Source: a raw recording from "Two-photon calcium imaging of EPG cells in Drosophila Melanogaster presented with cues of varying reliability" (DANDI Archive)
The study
The authors image EPG head-direction (compass) neurons in head-fixed Drosophila walking on an air-supported ball, with a visual stripe and/or wind as direction cues. They ask how cue reliability shapes the head-direction signal, and how cues are combined and learned. EPG axons tile the protocerebral bridge, a handlebar-shaped row of glomeruli; each half maps the full circle of directions.

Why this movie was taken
It is one of many recordings in the collection, here with a bright stripe rotating in open loop, independent of the fly's turns. Stripe speed, direction and position are not in the file. Adult female, fly 65, 60D05/GCaMP7f (brighter when calcium rises); the bridge runs across the frame. Top: fluorescence, mean of 12 planes. Bottom: rise above each pixel's 20th percentile; leftover brain movement also shows there. Whole recording, 0 to 29.88 s, 138 frames (about 0.22 s apart), two volumes averaged per frame; two-photon, rotated 90 degrees, in-plane motion corrected (up to 3.8 raw px), fixed contrast, no bleaching correction noted. Scale not recorded. Cumulative heading on the ball: 0 at 0 s, 94 at 6 s, 234 at 11 s, 292 at 20 s, 261 degrees at 27 s.

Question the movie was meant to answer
Does EPG activity in the bridge change in place or strength while the stripe rotates, and how does any change relate to the fly's own turning?

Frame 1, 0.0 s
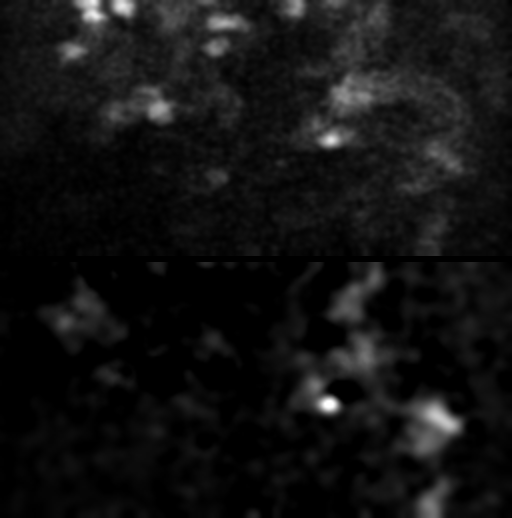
EPG neurons hold the fly's sense of direction as a localized patch of activity. In other work, their dendrites divide the ellipsoid body ring into wedges, and their axons carry the same map to the bridge, so one heading normally appears as two matched peaks, one per half (PMC9477501). Recurrent excitation and broad inhibition keep the pattern compact. Turning signals, relayed by PEN neurons, shift it around the ring, while visual ring neurons anchor it to landmarks through plastic inhibitory synapses. Here the stripe rotates regardless of the fly's turns, so the two inputs can disagree, and the peaks' motion can show which one the compass follows.

At the start, no heading peak can be read from the EPG neurons. GCaMP7f looks elevated in one small, intense spot near the middle of the bridge and in a broader patch at the outer end of the same side, with only a weak rise on the opposite side, so a matched pair is not evident. These two features are probably an onset effect of the brain settling in depth rather than EPG firing: another open-loop recording of the same fly opens with the same two. Several compact bodies along one edge, probably EPG somata, are bright in raw fluorescence yet barely above their own baseline, so their brightness probably reflects resting signal or expression.

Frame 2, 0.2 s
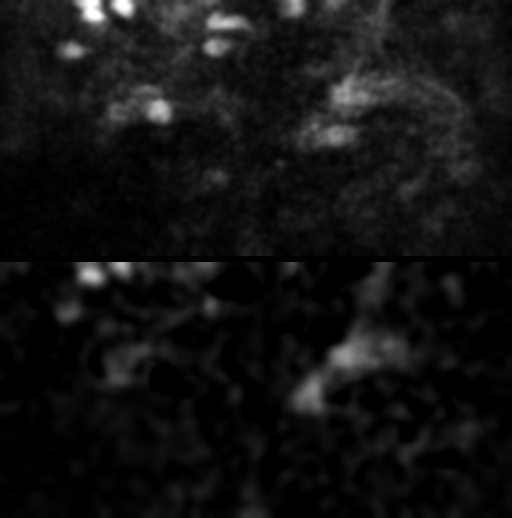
The apparent jump in EPG activity is probably mostly brain movement, not the compass shifting. The intense spot near the bridge's middle and the outer patch on the same side both collapse within about 0.2 s, while a moderate rise now spans the inner part of that half. GCaMP7f usually takes a few hundred milliseconds to fade, so such a complete loss is hard to explain by falling calcium alone. The probable somata also brighten abruptly above their baselines, as tissue moving through the focal planes could produce.

The fly's recorded heading changes by only about 5 degrees over the whole first second, far less than one glomerulus's share of the map (about 45 degrees), although a brief turn and return within that second is possible. The inner band, with a faint rise on the opposite half, may be closer to the real EPG pattern, but needs to persist to count as a heading peak.

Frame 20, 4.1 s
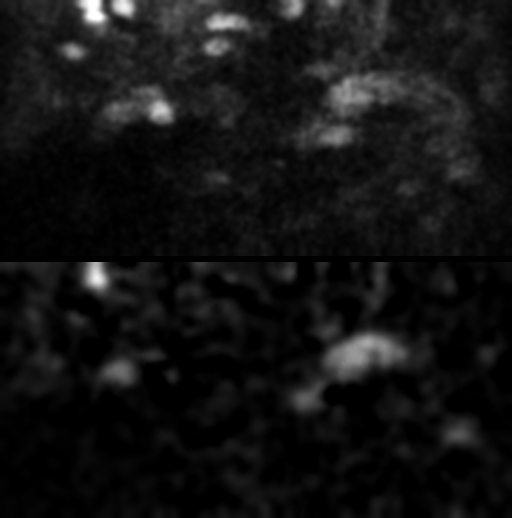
The EPG compass now shows a more credible heading peak, and it shifts between neighbouring glomeruli. Calcium first contracts to the innermost part of one half and stays there until about 2.2 s, then moves slightly outward by 2.6 to 2.8 s and holds through 4.1 s as a broader, stronger patch. A weaker patch on the opposite half disappears and returns with it, as expected if the same EPG population map feeds both halves. One probable edge soma rises with the patch while another, nearer the midline, fades. Uniform brain movement would not easily do this, so the 0.2 s inner band was probably at least partly real.

By 4.1 s the innermost spot is faintly back, alongside a weak rise near the outer end. Each half wraps the full circle, so these ends could represent adjacent headings, but this needs to persist.

The step does not follow the fly's own turns closely. Heading on the ball gains about 47 degrees between 1 and 2 s, mostly while the peak stays innermost, and hardly changes between 2 and 3 s, when the peak moves out; it gains another 55 degrees between 3 and 4 s while the peak holds. Turning could act with a delay, but input from the rotating stripe is at least as likely.

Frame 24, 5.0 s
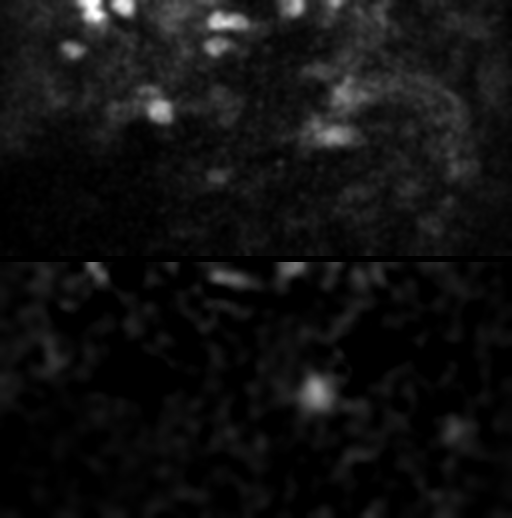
The EPG compass appears to hand its peak back to the innermost part of the bridge half where it was strongest. Calcium in the broad patch fades over roughly half a second, a plausible GCaMP7f decay, while the innermost spot persists and strengthens through 5.0 s as the sharpest peak. This gradual exchange fits recurrent excitation building in one group of EPG neurons as inhibition quiets its neighbours. The weak outer-end rise lingers, then dims, still compatible with a map that wraps.

The opposite half's patch fades too, with no clear new partner. A peak at the innermost end should pair with the far outer end of the other half, which is too dim here to show one, so a missing partner does not rule out a real peak. The elevated probable soma dims with the patch, supporting a shared cell; streaks on other somata suggest slight movement.

Having moved outward earlier, the peak has now reversed. The fly's heading turns back only about 19 degrees between 4 and 5 s, under half a glomerulus's share, so its own turning is too small to explain the step alone; stripe input, competition between the cues or drift could.

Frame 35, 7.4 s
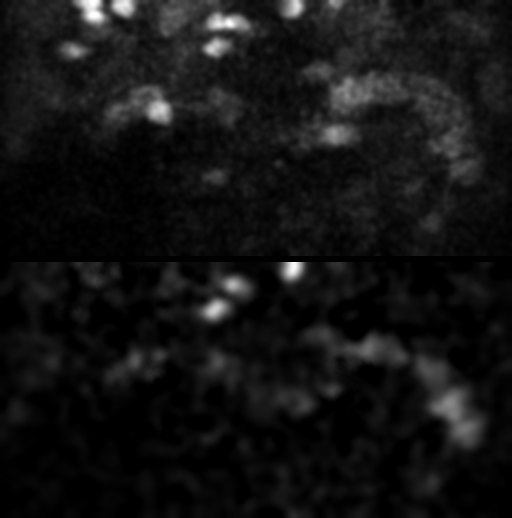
The EPG compass probably carries its peak around the map's wrap point during a fast turn. The peak first moves outward to the neighbouring patch by 5.5 to 5.7 s, weakens by 5.9 s and is back innermost at 6.1 s. That last return is fast for GCaMP7f, so slight movement may contribute.

From 6.1 to 7.0 s activity passes from the innermost spot to the outer end, both active together for a time, as expected for neurons with neighbouring headings on a circular map. By 7.4 s the inner spot has faded and calcium spreads inward from the outer end along the arch, with weak rises on the opposite half.

The fly's heading increases by about 76 degrees between 6 and 7 s, its largest recorded one-second turn so far and close to two glomeruli's share. The peak's route, innermost to outer end and then inward, is also the direction EPG peaks take for the same turn sign in a closed-loop recording of another fly. Self-motion input through PEN neurons is therefore a reasonable cause, though the stripe could still contribute.

Several probable somata nearer the midline brighten from about 6.3 s, together with the outer end. They may be EPG cells tuned to that heading, though a focus shift could do this.

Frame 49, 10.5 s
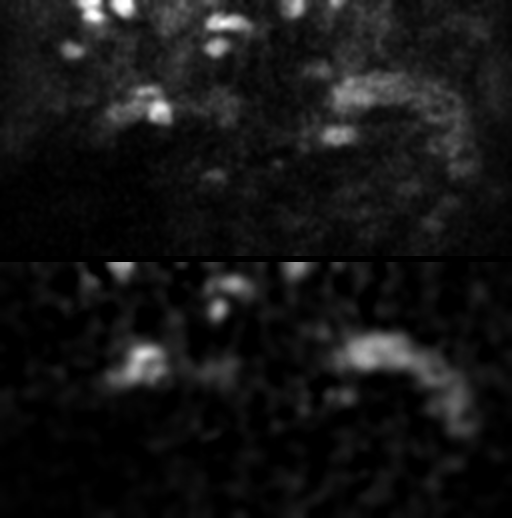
The EPG population changes both strength and place. Calcium peaks at 7.9 s along the arch, strongest at its outer end, with two patches on the opposite half. By 8.5 s both halves have dimmed, leaving the outer-end and innermost activity together until about 9.4 s. Those two ends carry neighbouring headings, so the peak may have straddled the map's wrap point rather than simply gone quiet. The arch then refills from about 9.6 s, and by 10.5 s the peak is in its inner part, with a strong patch opposite.

The halves rise and fall together, as a shared map requires. The probable somata nearer the midline stay elevated with the outer end, which argues against a uniform focus loss, though the innermost spot brightening as the arch dims could partly reflect depth movement.

By 10.5 s the peak is again near its 4.1 s position, although the fly's heading has changed by about 130 degrees. Between 7.9 and 10.5 s it turns by only some 50 degrees, much less than the move from outer end to inner arch covers. That weakens simple tracking of its own turns and makes the rotating stripe a likely contributor, although its position is unknown.

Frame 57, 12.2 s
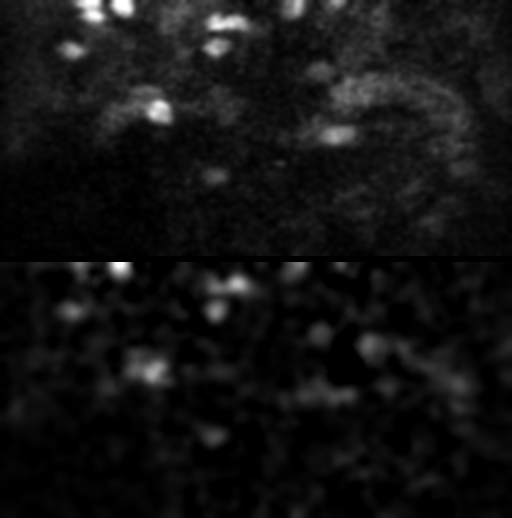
The EPG compass first holds its heading peak, then loses it. Until 11.3 s, calcium stays concentrated in the inner arch with its strong partner on the opposite half, so this is the most persistent matched pair so far. Both then dim as the arch peak spreads slightly outward around 11.8 s; the arch falls close to baseline by 12.2 s, over roughly a second, a plausible GCaMP7f decay after firing drops, while the opposite patch shrinks but outlasts it. A faint innermost band appears, too weak to count as a new peak.

The fly's own turning does not explain the loss: heading goes on increasing by about 23 degrees between 11 and 12 s, much as in the seconds before. The stripe may do so. In other open-loop recordings of this collection the EPG pattern repeats at a fixed interval (about 3.8 or 1.9 s) across flies whose own turning differs, as input from a rotating stripe would produce.

Several probable somata stay elevated, and compact bodies outside the arch brighten as it fades, so a slight depth shift may exaggerate the loss. The opposite remnant, now centred on a constantly bright body, may partly reflect that too.

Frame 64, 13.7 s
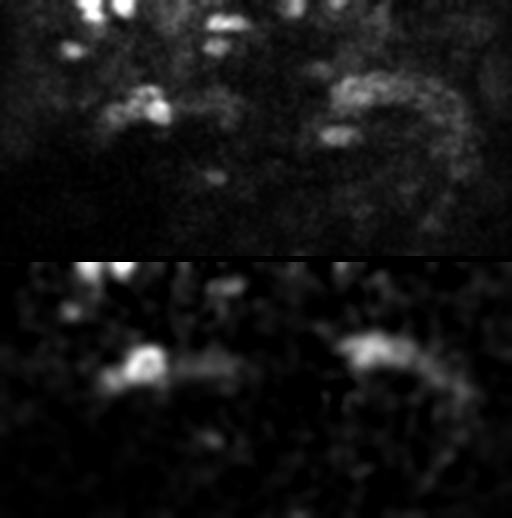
The EPG compass first falls nearly silent along the arch, then rebuilds its matched pair of peaks close to where it lost them. Through 13.1 s calcium is near baseline across the arch, with a weak innermost band left, and the opposite patch is reduced mainly to the constantly bright body. From 13.3 to 13.7 s the inner arch and the opposite patch rise together, with a weaker spread toward the midline. Tissue around the bright body lights up too, so this is more than that body flickering.

Two probable somata at the edge brighten alongside, which favours renewed firing. Compact bodies nearer the midline dim meanwhile, so a slight depth change may add to the rise.

The fly turns by about 27 degrees between 12 and 13 s and back by as much in the next second, so its net heading hardly changes; that fits the peak's return but not its disappearance. The arch last refilled about 3.5 to 4 s earlier, near the repeat interval of EPG activity in other open-loop recordings. A stripe coming round again could therefore have re-imposed the peak, although its position is unknown; a heading retained in weak activity is the alternative.

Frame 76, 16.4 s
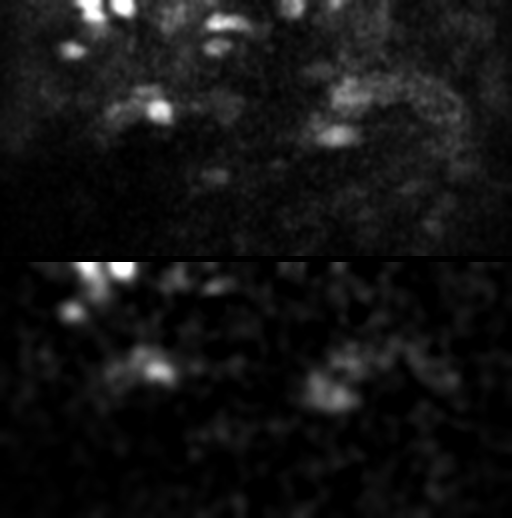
The EPG compass sharpens its restored pair of peaks, then loses them again. Through 15.0 s calcium builds in the inner arch and its opposite partner, while the weak spread toward the midline and down the outer arch fades. This fits recurrent excitation reinforcing the favoured neurons as inhibition quiets the rest. The pair holds its place for about two seconds, even though the fly's heading swings by about 30 degrees between 14 and 15 s and half-way back by 16 s.

Both peaks weaken from about 15.5 s and drop steeply after 15.9 s, as at 12.2 s. The innermost spot meanwhile strengthens and widens, possibly another handover rather than a pure loss of drive. Peaks in the two halves normally shift in the same direction, so the opposite one should move outward. That part of the opposite half is nearly dark in this fly, so its absence is uninformative. In a recording of another fly with both halves well visible, innermost activity in one half does come with far-outer activity in the other. The innermost spot also covers a persistently bright body, so a depth shift may contribute. Edge somata stay elevated, which argues against a uniform focus loss.

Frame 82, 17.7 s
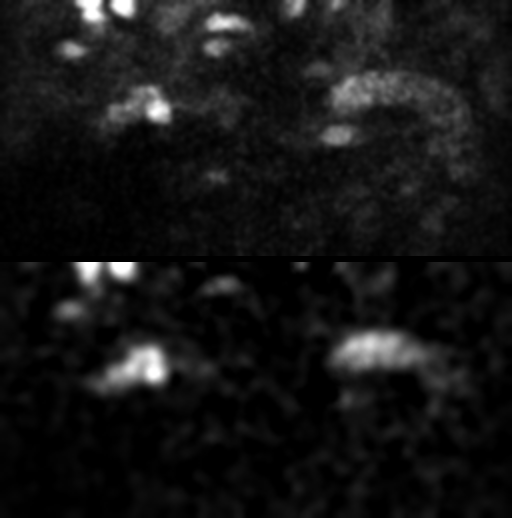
The EPG compass keeps only its innermost activity for about a second and then quickly rebuilds its heading peak in both halves. Until 17.2 s the arch stays weak and the opposite patch shrinks almost to the constantly bright body. By 17.7 s calcium has surged in the inner arch and its partner, which spreads well beyond that body. The near-simultaneous rise over about half a second suggests shared input restarting both halves, with recurrent excitation probably amplifying it.

The peak returns close to its 15.0 s place, and the innermost spot fades to near baseline as the arch refills. The handover at 16.4 s was thus an excursion of about a second. Competition between neighbouring EPG groups or a real move of the peak could produce it, but so could a repeated depth shift, especially as one smaller edge soma dims.

The fly's own turning is too small to drive this: heading falls by about 10 degrees between 16 and 18 s. This rise comes about 4 s after the last one, again close to the repeat interval in other open-loop recordings, so the rotating stripe is a likely pacemaker, though unproven without its position.

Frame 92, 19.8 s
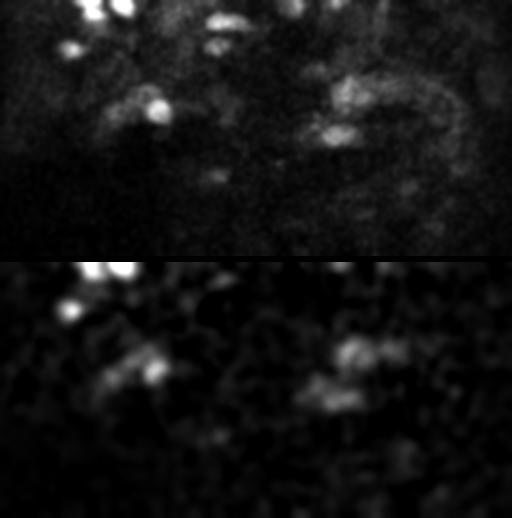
The EPG compass holds its matched peaks for about 1.5 s, then abruptly loses strength in the arch. Calcium in the inner arch and its opposite partner peaks around 18.3 to 18.8 s without changing place, eases slightly, and falls steeply after 19.4 s. The fly's heading increases by about 29 degrees between 18 and 20 s, less than one glomerulus's share, which fits the stable position but not the sudden fall.

By 19.8 s the arch retains calcium mainly at its inner end, while the neighbouring innermost spot has strengthened and spread toward the midline. This could be an inward step between adjacent EPG groups. The opposite peak should then move outward; its outer flank persists as a weak separate patch, but the constantly bright body still dominates and the far outer end is too dim to follow, so the match is only suggestive. The innermost spot has repeatedly risen as the arch fell, so a peak moving back and forth, competition between groups or recurring depth shifts remain possible. The smaller edge soma stays elevated, arguing against a uniform focus loss.

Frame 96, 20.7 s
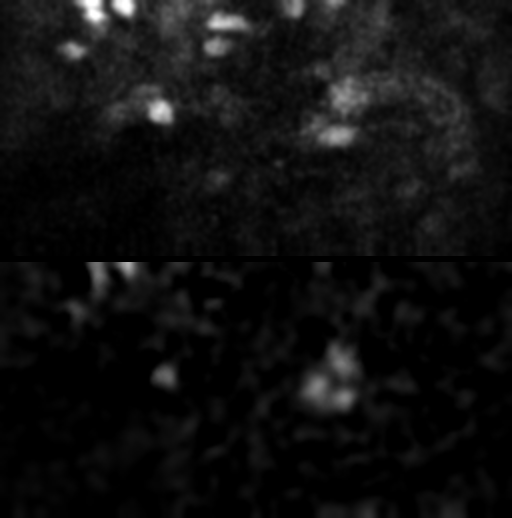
The EPG compass leaves the arch again, with activity confined to the innermost part of the stronger half. The inner arch and its opposite partner hold until 20.1 s, then collapse together by 20.3 s. The shared fall fits a loss of common drive or a peak moving on, but 0.2 s is fast for GCaMP7f decay, so slight movement probably contributes. The opposite patch's outer flank disappears, leaving only the constantly bright body. A partner farther out would lie in the part of that half that is nearly dark, so the inward step suggested at 19.8 s is neither confirmed nor excluded.

The innermost spot outlasts the collapse, and the arch's inner end recovers beside it by 20.7 s, perhaps a weak residual peak held by recurrent excitation. Edge somata that stayed elevated through earlier lulls now fade over about 0.6 s, which could reflect calcium clearing or a depth shift, so they no longer argue against focus loss.

The fly's heading turns back by about 18 degrees between 20 and 21 s, under half a glomerulus's share, so its own turning is unlikely to cause this change alone.

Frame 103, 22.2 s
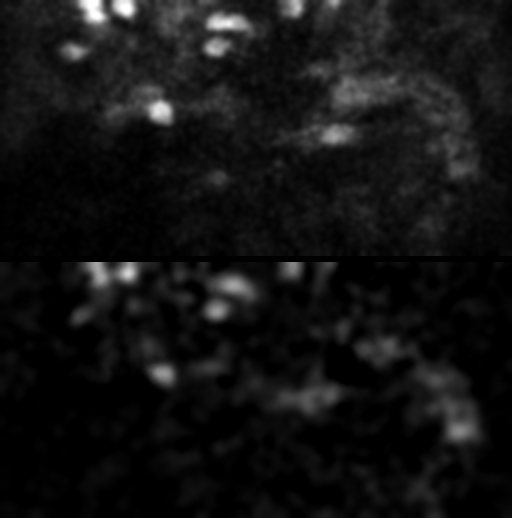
The EPG compass briefly restores its matched peaks, loses them, and then shows activity near its map's wrap point. From 20.9 to 21.4 s calcium leaves the innermost spot and fills the inner arch, while the opposite patch again spreads beyond the constantly bright body. Both then collapse by 21.8 s as the innermost spot returns. The outer end follows at 22.0 s, and by 22.2 s calcium extends into the outer arch.

Innermost and outer-end neurons represent neighbouring headings, so this resembles the 7.4 s pattern and may be a peak crossing the wrap. A weak new rise on the midline side of the opposite patch is where a partner for the outer end should appear, but it is faint and the innermost spot persists.

The fly's heading increases by about 45 degrees between 21 and 22 s, one glomerulus's share and its largest one-second turn since the 76 degrees at 6 to 7 s. Both turns have the same sign and both come with the same innermost-to-outer-end move, so self-motion input is a plausible cause. It is not a fixed rule, since turns of similar size before 4 s produced no such crossing. Several probable somata nearer the midline brighten with the outer end, as they did then, which favours the same EPG cells being recruited again over a chance depth shift.

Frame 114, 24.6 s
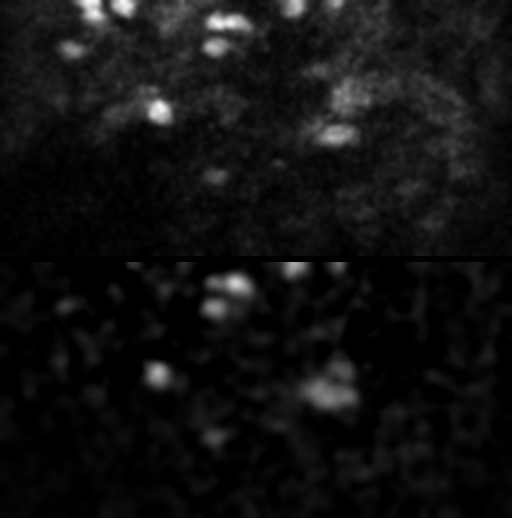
The EPG compass briefly strengthens the peak near its map's wrap point, then withdraws to its innermost end. By 22.7 s calcium climbs at the outer end and along the outer arch as the innermost spot weakens. The new midline-side patch on the opposite half strengthens with it. That pairing is what a shared map predicts, so the 22.2 s wrap crossing is more credible, although a separate inner-arch rise makes the peak broad.

The outer end then fades by 23.1 s while the inner arch holds, and by 23.6 s both halves are weak. The fly's heading turns back by about 30 degrees between 22 and 23 s and then changes little to 24 s. The reversal fits a peak that fails to go on around the map, but not the later fading, for which stripe input or unstable competition could account.

From 23.8 s only the innermost spot rebuilds, persisting to 24.6 s without a visible partner; its expected partner lies in the dim outer part of the opposite half. It again overlies a bright body, and a separate compact body brightens too while some edge somata dim, so a depth shift may contribute and this is not yet a secure heading peak.

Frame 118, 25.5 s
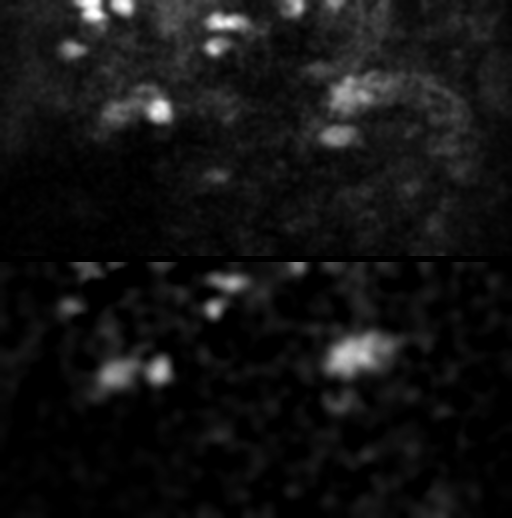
The EPG compass rebuilds its matched heading peaks, the same restart seen at 13.7, 17.7 and 20.9 s. The innermost spot weakens first, by 24.9 s. Calcium then returns weakly to the inner arch at 25.1 s and surges there by 25.3 to 25.5 s, while the opposite half's patch rises in step. That near-simultaneous start fits renewed shared drive amplified by recurrent excitation, and the innermost spot's fade fits inhibition or a peak moving outward from there.

The opposite patch is a more secure partner this time: it appears at 25.1 s beside the constantly bright body, on its outer side, so it is not simply that body's flicker. A compact body nearer the midline fades too, so a depth shift may still exaggerate the exchange.

The peaks return close to their earlier favoured place, at about the same 4 s spacing as the restarts before. The fly's turns show no such spacing: heading falls about 14 degrees between 24 and 25 s, then starts a faster turn the same way. A stripe that comes round regularly is the more likely source of the renewed drive, though its position is not recorded.

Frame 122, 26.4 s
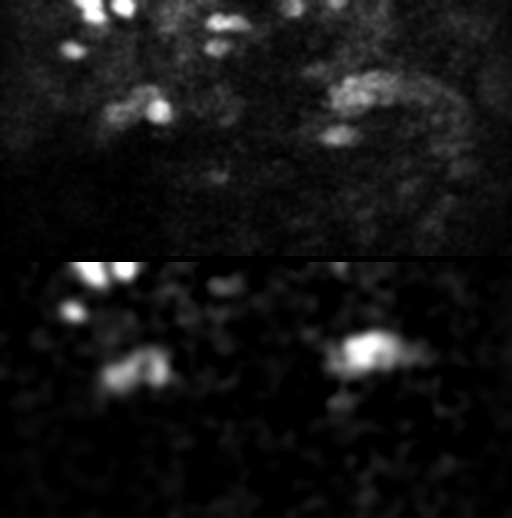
The EPG compass strengthens its restored peaks and probably nudges them together along the map during a turn. In the stronger half, calcium keeps building in the inner arch; its brightest part moves slightly outward by 26.2 to 26.4 s, with a weak tail spreading farther along the arch. The opposite patch extends toward the midline from 26.0 s, forming a band around the constantly bright body. Both changes run the same way across the bridge, as a shared map predicts, making this a better-matched shift than the proposed steps at 16.4 and 19.8 s.

The compact bodies barely move, so sideways brain motion is too small to explain it. However, edge somata brighten steadily while those nearer the midline fade. That could be different EPG cells taking over, or a depth shift that also reshapes the peaks.

The fly's heading falls by about 52 degrees between 25 and 26 s, its fastest turn in that direction so far. An outward move is what that turn sign predicts, opposite to the inward, wrapping moves at 7 and 22 s, so self-motion input may have helped. The shift is much smaller than the turn, however, and the stripe could contribute.

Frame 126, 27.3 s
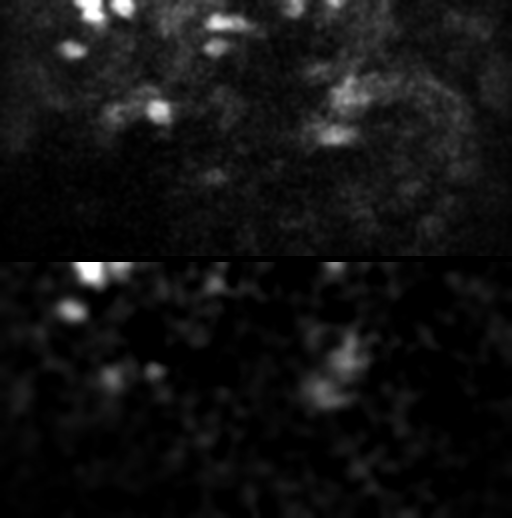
The EPG compass weakens again, and its small outward step at 26.4 s reverses as it fades. Calcium in the inner arch declines steadily over about 0.9 s, a pace that GCaMP7f decay can explain more easily than the abrupt collapse at 20.3 s. The outer tail goes first, then the outer part of the peak, so what remains lies closer to the innermost spot, which brightens clearly only by 27.3 s.

The opposite patch fades in parallel. Its side near the constantly bright body weakens early, leaving the outer flank slightly stronger. That is the direction expected if the whole map steps back, but both remnants are faint.

The fly's heading swings back by about 33 degrees between 26 and 27 s, the turn sign that should carry the peak inward, so the reversal fits its own movement in direction. Similar innermost rises have followed the arch peak in most earlier cycles, with smaller turns of either sign, so turning cannot be the only cause; release of neighbouring EPG neurons from inhibition or the stripe could act as well. A depth shift remains possible: one edge soma dims while others stay elevated.

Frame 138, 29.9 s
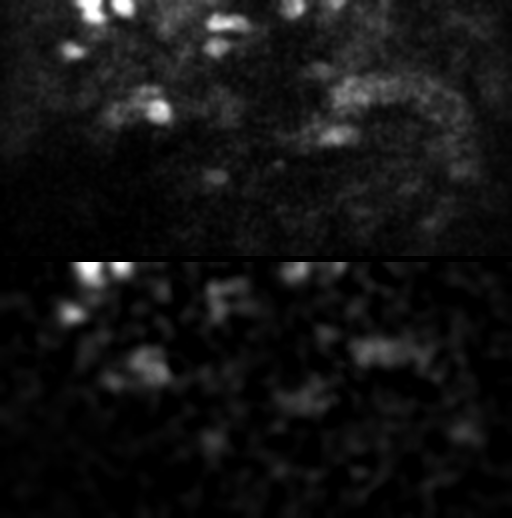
The EPG compass restarts once more, and this time its matched peaks travel along the map before weakening. Through 28.1 s only the innermost spot stays active. By 28.6 s calcium bridges from there into the inner arch as the opposite patch returns, and by 29.0 s the innermost spot has faded while both peaks strengthen. The arch peak then moves outward, unevenly, through 29.9 s as the opposite patch loses its outer flank and shifts toward the midline. Both moves run the same way across the bridge, making this the clearest matched shift so far, probably carried by PEN input, visual input or both. Ball heading after 27 s is not given, so a turn cannot be checked.

By 29.9 s both peaks are dim, and midline-side somata brighten, so a depth shift may contribute.

Over the recording, arch and innermost activity alternated with a period of about 3.8 s. The other recording of this fly and one of another fly show nearly the same period, two more flies show 1.9 s, and a closed-loop recording shows neither. The rotating stripe therefore probably paced the EPG pattern, while turning added occasional shifts, as at 7 and 22 s.

